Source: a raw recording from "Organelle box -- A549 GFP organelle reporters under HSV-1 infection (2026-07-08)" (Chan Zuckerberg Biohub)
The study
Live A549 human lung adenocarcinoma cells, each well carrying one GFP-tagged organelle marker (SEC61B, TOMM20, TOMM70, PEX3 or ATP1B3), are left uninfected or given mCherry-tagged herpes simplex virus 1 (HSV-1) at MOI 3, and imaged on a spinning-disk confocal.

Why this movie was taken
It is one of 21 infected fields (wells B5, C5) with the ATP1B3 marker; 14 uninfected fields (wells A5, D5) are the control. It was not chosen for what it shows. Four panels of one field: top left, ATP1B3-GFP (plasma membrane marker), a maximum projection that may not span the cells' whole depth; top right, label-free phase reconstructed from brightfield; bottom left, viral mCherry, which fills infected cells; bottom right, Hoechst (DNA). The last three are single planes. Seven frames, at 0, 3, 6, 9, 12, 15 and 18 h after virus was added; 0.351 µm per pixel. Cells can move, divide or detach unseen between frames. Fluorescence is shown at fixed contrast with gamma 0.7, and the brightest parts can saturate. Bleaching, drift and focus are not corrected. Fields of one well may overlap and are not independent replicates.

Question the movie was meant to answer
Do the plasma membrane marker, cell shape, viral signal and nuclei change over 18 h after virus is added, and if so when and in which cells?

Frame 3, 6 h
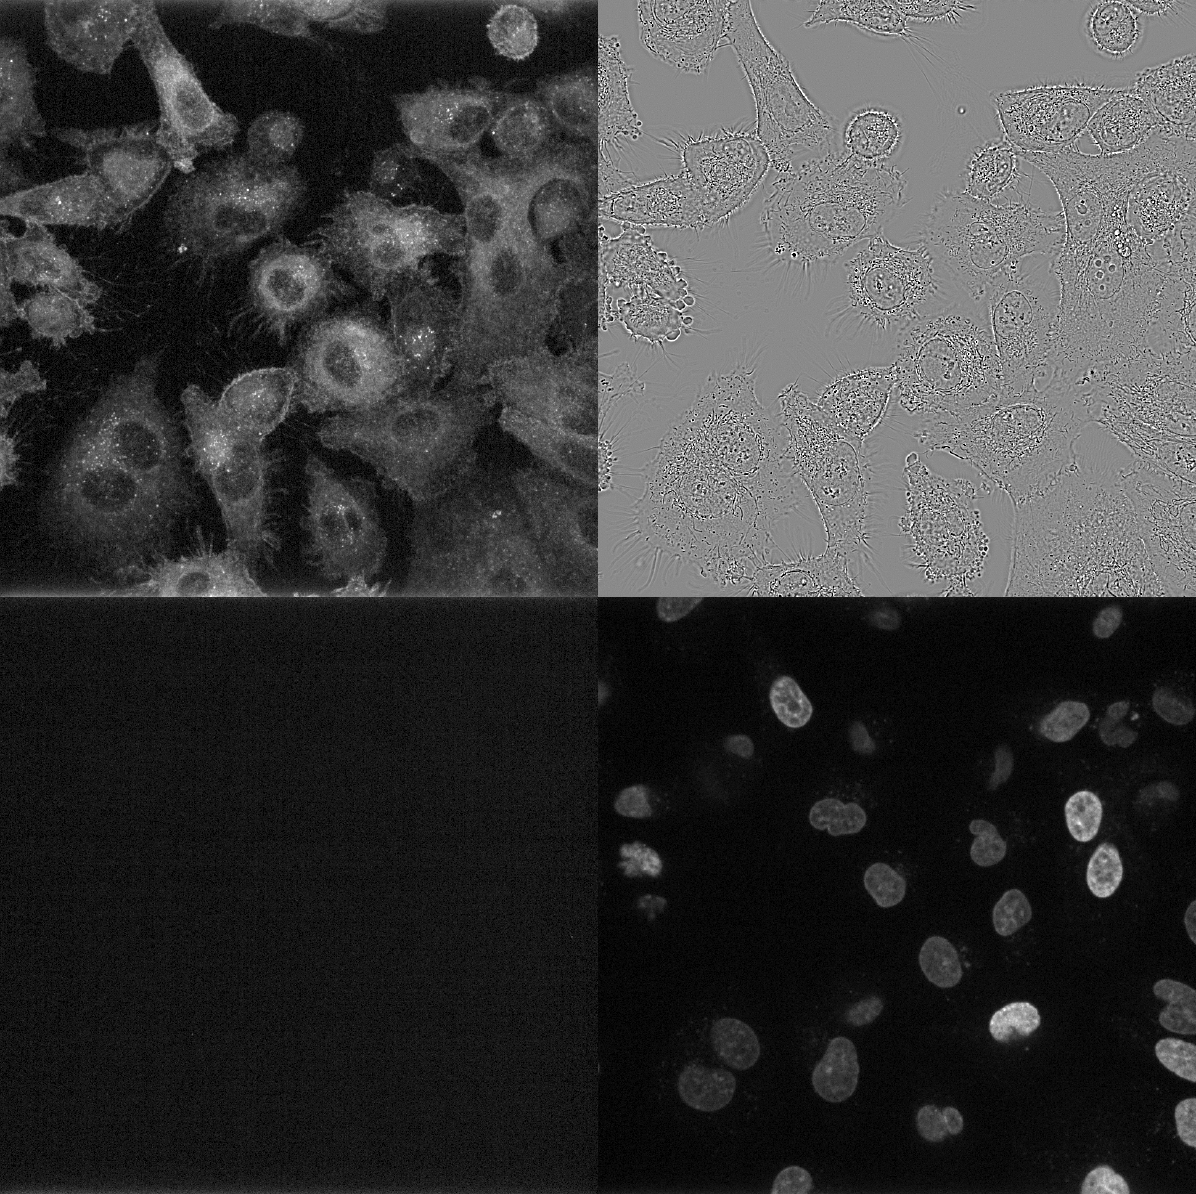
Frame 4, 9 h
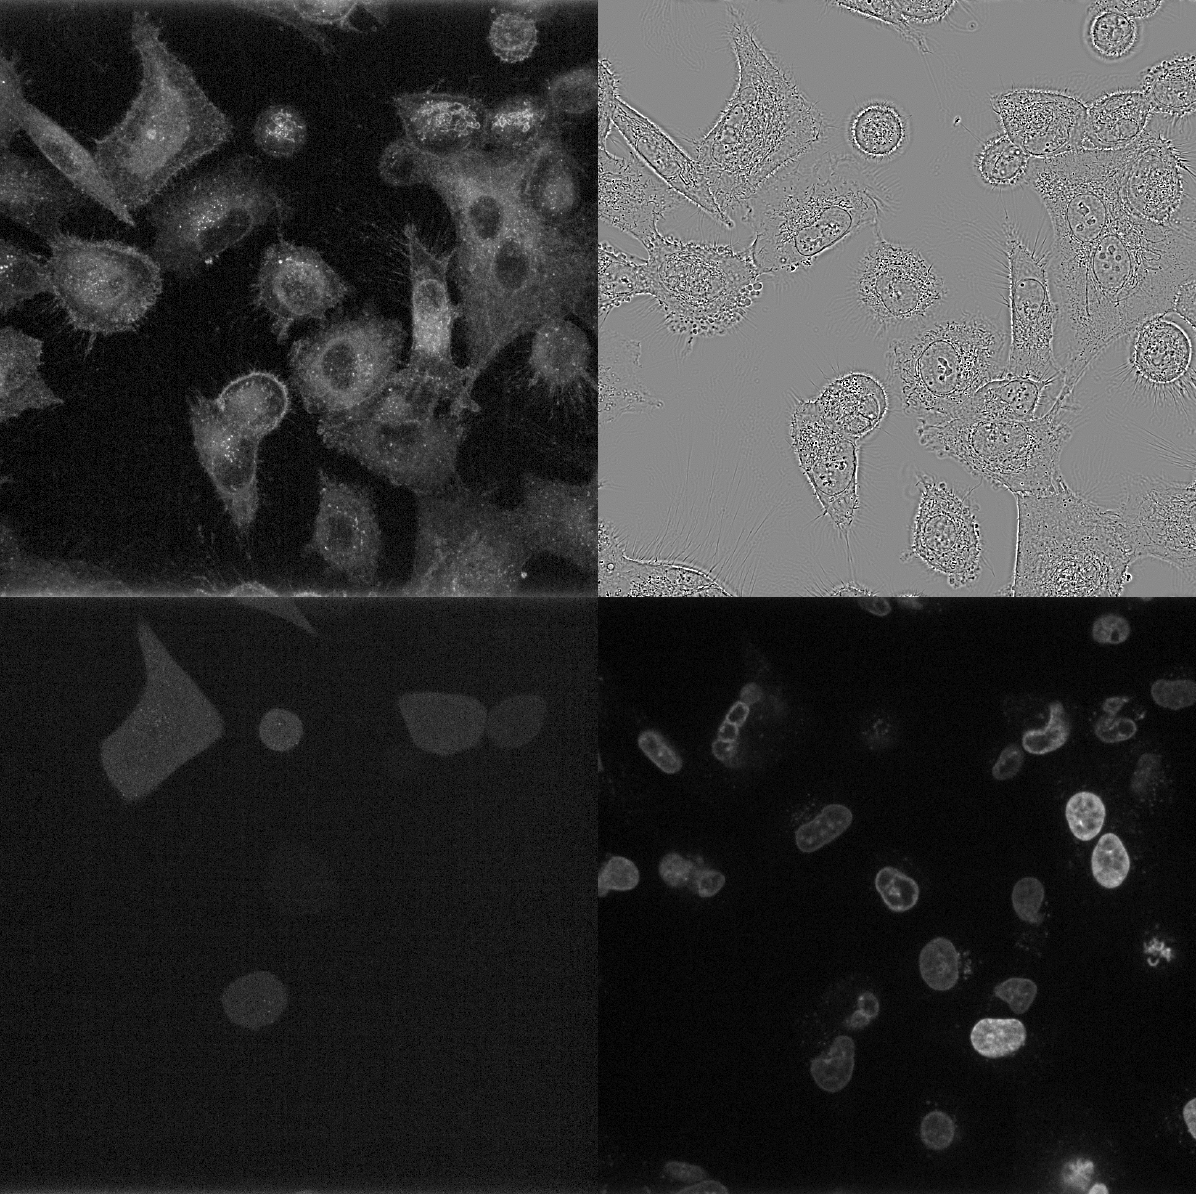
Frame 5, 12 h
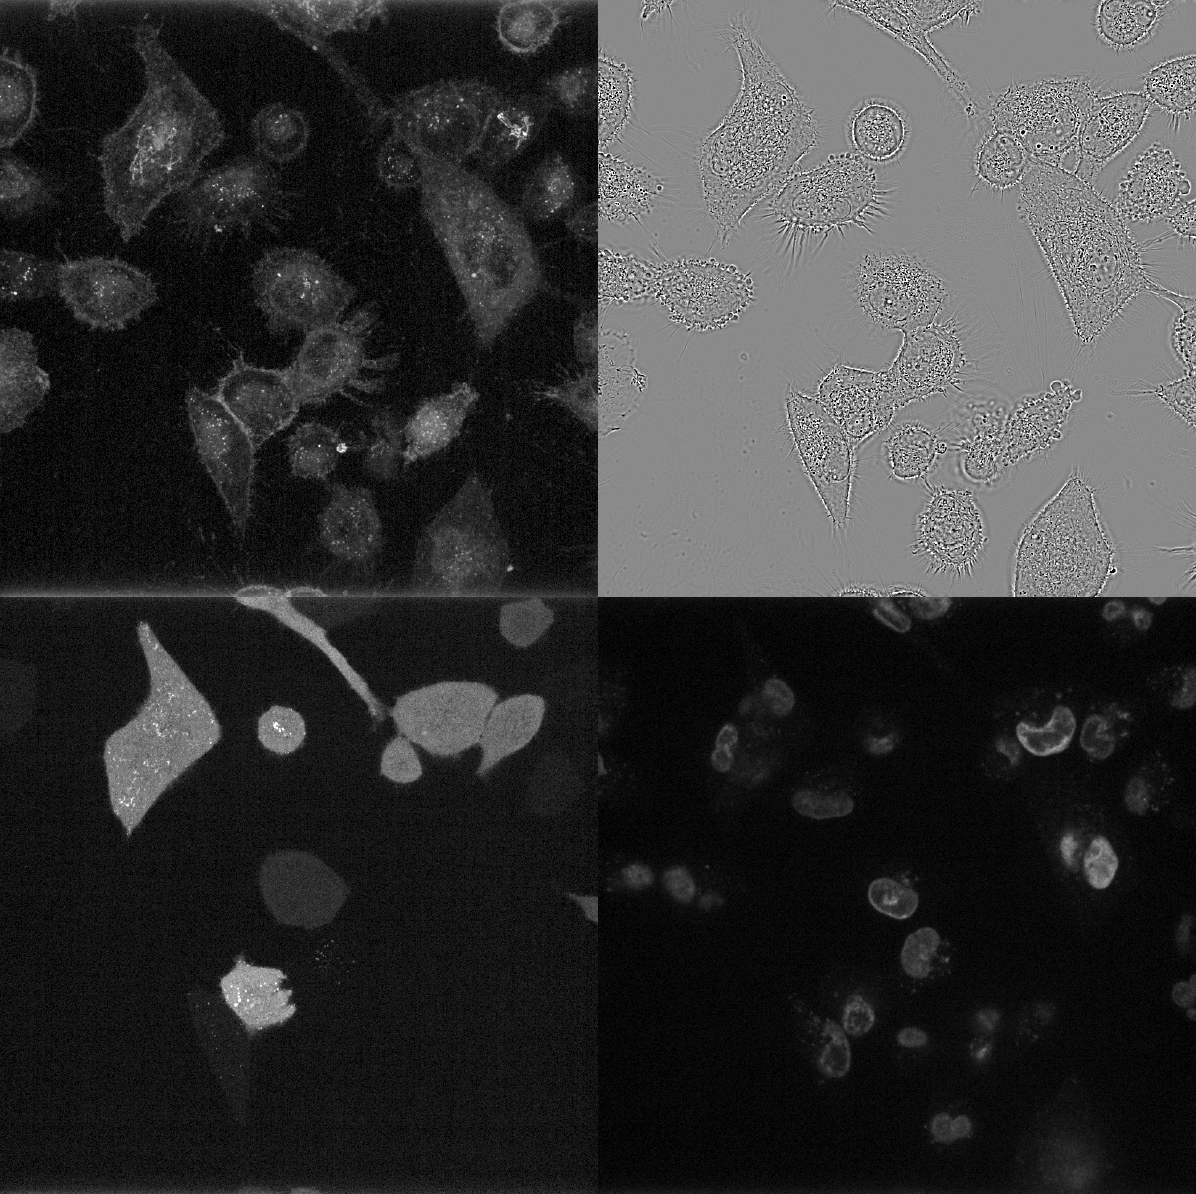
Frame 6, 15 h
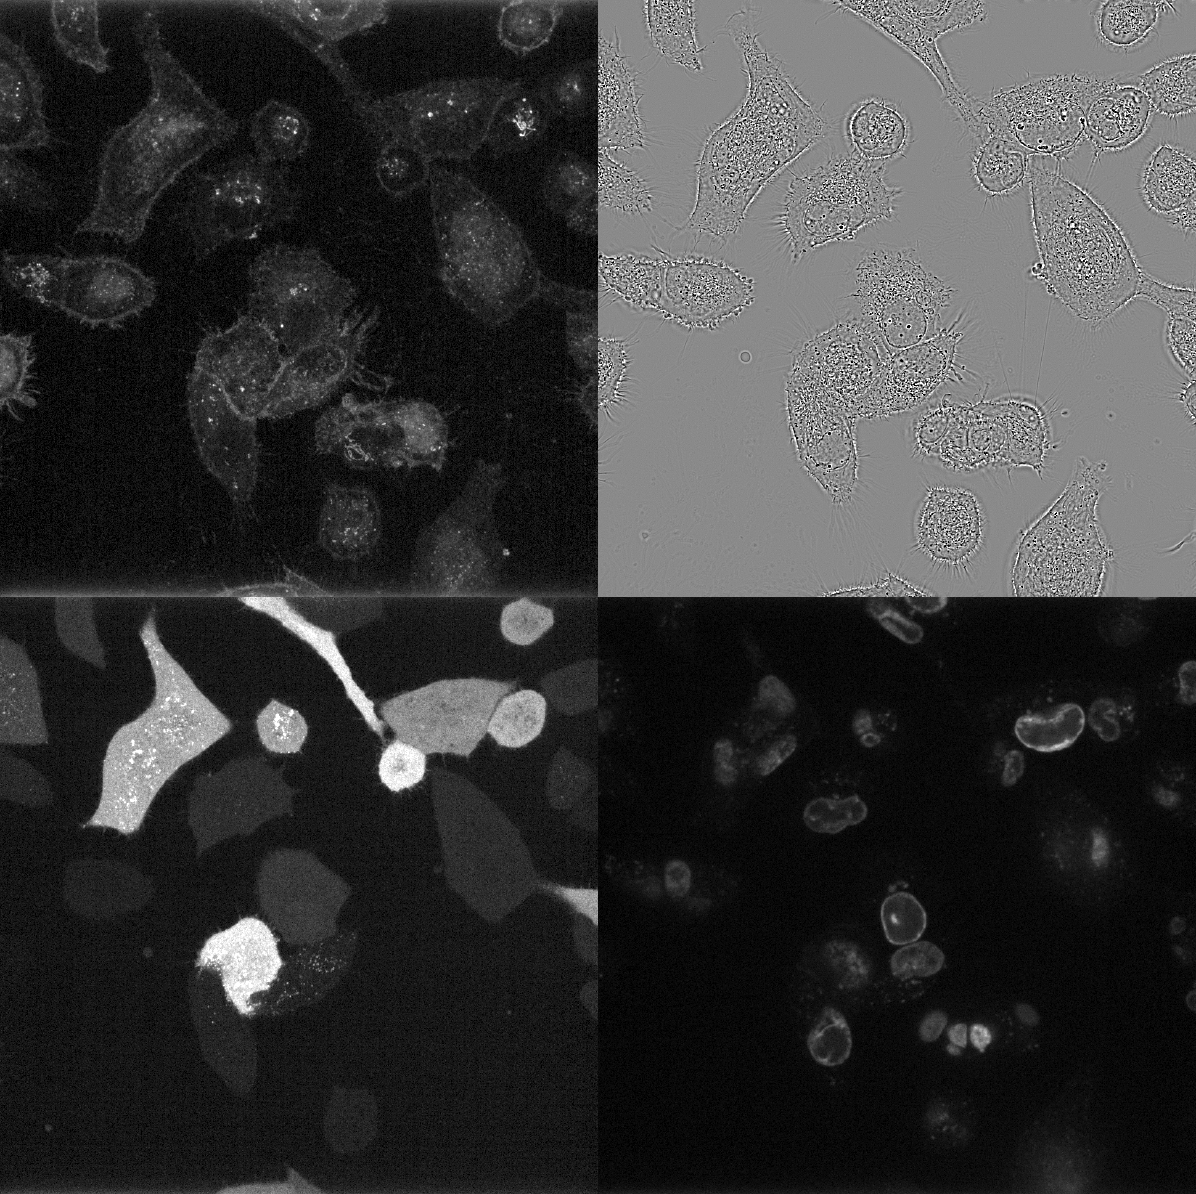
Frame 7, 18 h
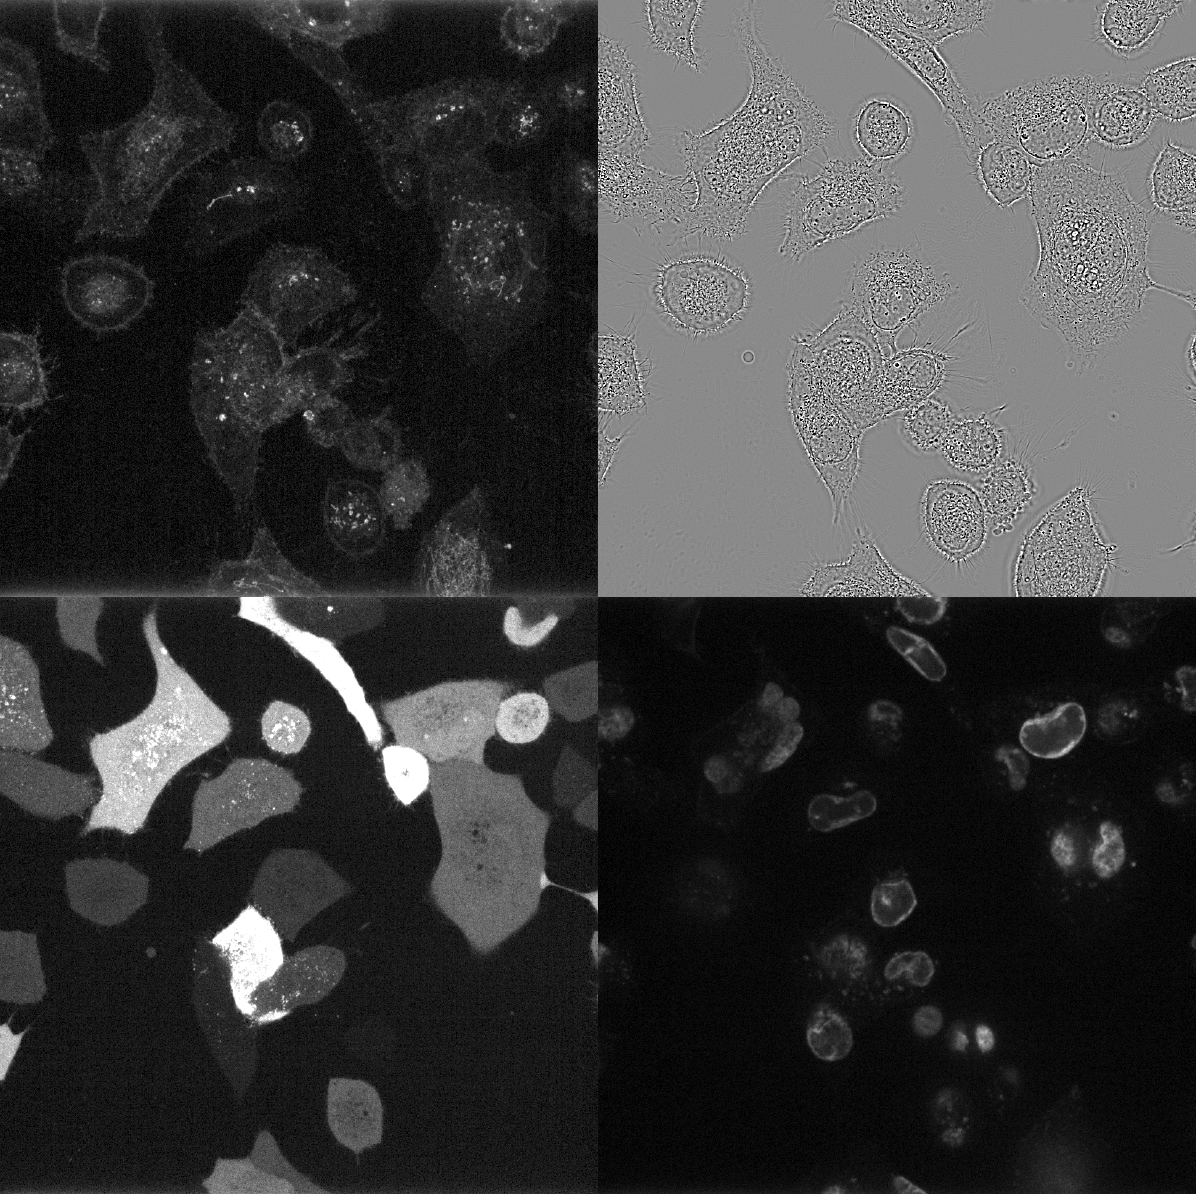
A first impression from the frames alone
A strip-like infected cell extends until its tip reaches a small round cell, and the two become among the brightest in the field. Seen: at 9 h only a faint mCherry wedge shows at the top edge. By 12 h a long, narrow positive cell reaches toward the small round cell, which was barely positive at 9 h. Both then brighten steeply to near saturation by 18 h. The notes do not describe this cell. Known: alphaherpesvirus US3 kinase can induce cell projections that help spread. Inference: directed elongation, sister cells with a shared history, a retained bridge, or extra virus passed at the contact could explain the paired rise; coincidence remains possible.

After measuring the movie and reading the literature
Infected cell regrows across a gap cells left
A long virus-filled cell that seemed to reach out to a small round cell was growing over ground that cells had covered six to nine hours earlier and that fine threads still crossed, and nothing measured requires virus to have passed between the two.

What cannot be tested here comes first: whether virus guides the movement, whether virus passes between the two cells, and whether the cell that withdrew is the one that returned. Frames are 3 h apart, viral colour is one plane, and there is no kinase mutant.

The event is real. The strip's in-field length rises from 19.6 to 65.8 µm between 9 and 18 h, and it and the small round cell become two of the brightest cells, both mostly saturated by 18 h.

The earlier frames change its meaning. At 3 h a spread cell already fills this space. By 6 h it is empty except for fine fibres, still there at 9 h, before or as viral colour appears. The 12 h strip lies wholly inside the 3 h footprint, against 61% of the local gap, about 4-6 degrees from the fibre direction. Against guidance: one contiguous object gives no significance test, a strip between two fixed ends would align anyway, and the beaded fibre is outside the 12 h outline.

The paired brightening does not require transfer but does not exclude it. The small cell was weakly positive at 9 h. From 12 to 15 h, 2 of 9 other cells rose at least as fast and 7 rose more slowly, and the pair made the two largest absolute gains. At 12 h a gap of 5-6 µm separates them on one profile, although both meet the large neighbour. A dip remains at 15 and 18 h, arguing against wide cytoplasmic continuity in that plane.

One cell in 1 of 3 other infected fields (B5_8) likewise withdraws a tail, leaves fibres and refills the line, with a non-monotonic tip at 15 h and a second arm on the other side. In 1 of 2 uninfected fields a cell may also withdraw and re-extend, so this may be ordinary A549 behaviour.

Could processing create it? The advance appears in phase, GFP and mCherry, so the GFP projection alone cannot. Single planes could hide contacts or make a false gap, gamma and saturation blur the late ranking, and drift of a few µm is not excluded, which weakens the exact overlap.

The nearest opened paper (PMC7614879) describes respreading along retraction fibres after mitosis. What is left as new is two examples in infected, apparently interphase cells. Short-interval stacks with an actin label, in infected and uninfected cells, would decide.

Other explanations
1. Unguided spreading across the only open gap (about 11%): for, most nearby empty ground was former footprint; against, fibre alignment and the B5_8 line.
2. US3-type projection (about 12%): for, infected cell, late timing, known US3 effects; against, older occupied path and a nucleus-bearing cell body; no kinase mutant here. It could also act together with track guidance.
3. Virus or mCherry passed at contact (about 10%): for, cells in contact at 3 h, fibres at 6-9 h, indirect contact at 12 h, and the two largest gains; against, small cell already weakly positive at 9 h and two other cells rise as fast. Not excluded.
4. Sisters or retained bridge (about 6%): no division seen linking them and the fibres form a fan; lineage not resolved.
5. Drift, saturation or focus artefact (about 3%): advance is seen in phase, GFP and mCherry; saturation hides the exact 18 h ranking.

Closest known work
Nearest: PMC7614879 (passages opened) states that daughter cells respread along retraction fibres to re-occupy the mother's footprint. Same: fibres left on withdrawal and regrowth over the old footprint. Differs: mitosis, uninfected cells. Left as new: at most two examples in infected, apparently interphase cells.
PMC10904554 (passages opened): alphaherpesvirus US3 projections and nanotubes, including HSV-1 in HCEC and Vero cells; same, infected-cell connections; differs, thin tubes rather than a cell body refilling old ground.
PMC13431605 (passages opened): HSV-1 US3 raises F-actin at 6 h in N2A cells and late projections are proposed; differs, no tracked withdrawal and regrowth.
PMC10165398 (abstract opening only): rounding of interphase cells with retraction fibres. PMC6570482 and PMC10901367 (abstract openings only): cell-to-cell variation in HSV-1 infection.

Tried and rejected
My first draft said the small cell's rise was ordinary; the full comparison shows the pair in the upper part (2 of 9 others as fast), so that claim is narrowed. It also said drift was negligible; the GFP registration may lock to camera pattern and Hoechst shifts reach about 10 px, so that is narrowed too. The claim of absence in controls is withdrawn: in A5_6 an uninfected cell with fibres at 0 h is shrunken and blebbing at 3 h, and an elongated cell at nearly the same place reaches the upper pair by 6 h (identity uncertain). D5_5 was seen only as an overview. C5_6 and B5_13 gave no equally clear case, without systematic counting. B5_8 fibre angles (30.8, 11.6, 21.0, 13.1, 12.3 deg) are low-coherence and not used. B5_8's right tip ends close to the field edge, so a target beyond it is possible.

